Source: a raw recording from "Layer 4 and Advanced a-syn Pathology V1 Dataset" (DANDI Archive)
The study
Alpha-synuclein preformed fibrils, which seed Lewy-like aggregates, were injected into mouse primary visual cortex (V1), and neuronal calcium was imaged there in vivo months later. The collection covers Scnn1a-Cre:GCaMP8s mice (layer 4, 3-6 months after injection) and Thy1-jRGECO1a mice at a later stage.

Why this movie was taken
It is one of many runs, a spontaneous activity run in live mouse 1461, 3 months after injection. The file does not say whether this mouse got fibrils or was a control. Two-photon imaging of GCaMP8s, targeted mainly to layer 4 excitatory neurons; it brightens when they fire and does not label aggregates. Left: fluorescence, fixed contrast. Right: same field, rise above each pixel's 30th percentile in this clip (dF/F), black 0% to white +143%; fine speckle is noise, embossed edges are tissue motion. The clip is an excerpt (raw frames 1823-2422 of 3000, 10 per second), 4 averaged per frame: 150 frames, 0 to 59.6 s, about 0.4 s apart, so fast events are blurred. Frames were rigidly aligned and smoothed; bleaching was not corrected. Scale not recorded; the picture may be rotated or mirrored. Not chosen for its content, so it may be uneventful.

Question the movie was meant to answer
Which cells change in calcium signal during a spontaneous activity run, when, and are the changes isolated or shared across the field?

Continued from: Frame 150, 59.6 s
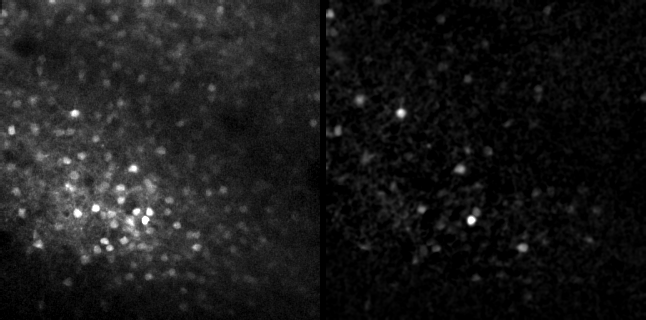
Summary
Layer 4 excitatory neurons in V1 fire under thalamic and recurrent drive, held in check by unlabelled inhibitory cells. Spikes admit calcium, GCaMP8s brightens, and pumps and buffers then clear the calcium. Two kinds of signal run through this minute. Somata fire sparsely and in turn. Beneath them, neuropil brightens across the field several times: by about 11% from 0 to 2.4 s, 18% at 24.0 s, 11% at 32.0 s and 13% at 53.2 s. Each of these comes as the tissue is displaced, which suggests movement of the animal. At 24.0 and 53.2 s most somata stay at or above baseline but rise less than the fibres around them.

More local recruitment follows: several group cells at 24.8 to 26.0 s, another subset at 32.0 to 32.4 s and a touching trio at 54.0 s. Long episodes dominate later: a sparse-facing neuron from 25.2 to about 34 s, its neighbour from 42.4 to about 54 s, then the first again from 54.4 s. A mid-group burst at 55.2 s reached its processes and had fallen to about a third by 59.6 s.

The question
The movie answers this partly. It clearly shows which somata rise and roughly when: isolated or staggered changes dominate, as at 0.8 to 1.6, 16.4, 42.4 to 52.0 and 55.2 s. No burst recruits most somata. Partial sharing is likeliest at 24.8 to 26.0 and 32.0 to 32.4 s, when several somata rise and outlast the haze, and in a sparse-side pair that rises together at 8.8, 11.2 and 12.8 to 14.0 s.

The neuropil signal is shared across the field. It could be arousal-linked or thalamic input to many fine processes; in other V1 work neuropil is coherent over hundreds of micrometres (PMC5519560). At 24.0 to 24.4 s it collapses while the tissue stays in place laterally, which argues against sideways motion, but a depth shift isn't excluded. Single spikes, order within one step and the effect of synuclein remain unresolved.

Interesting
1. The movements near 24 and 54 s bring in similar cells. The sparse-facing neuron, its neighbours, the mid-group pair, the flank cell and the upper-edge cell rise after both, and the overall change in activity after one resembles the other more than any other moment in the clip. This could be an ensemble recruited with arousal, though in darkness excitatory cells in layers 2/3 and 4 were largely unresponsive to running (PMC5030095). It could also be the same depth returning: fine texture of otherwise quiet tissue changes at about the same times. Confidence is moderate that cells recur, low for the cause. Test the full 3000 frames with behavioural tracking and a calcium-independent marker or volumetric imaging.

2. Two neighbours alternate: the sparse-facing cell and the later dominant neuron hold their long episodes at different times. They could compete through local inhibition or simply receive different inputs. The alternation rests on three episodes, one handover coincides with tissue movement, and both cells are quiet from about 5 to 22 s. Test cross-correlations over longer runs, then stimulate one cell holographically.

3. Some neurons stay raised for five to ten seconds, far longer than the indicator's half-decay of about 0.2 s (PMC10060165). Sustained spiking is probable. In other work, fibril-seeded mice showed more spontaneous activity in layer 2/3 of somatosensory cortex (PMC8643497), but a link to pathology here is speculative. Test with cell-attached recording and blinded fibril-versus-control comparison, with aggregates stained afterwards.

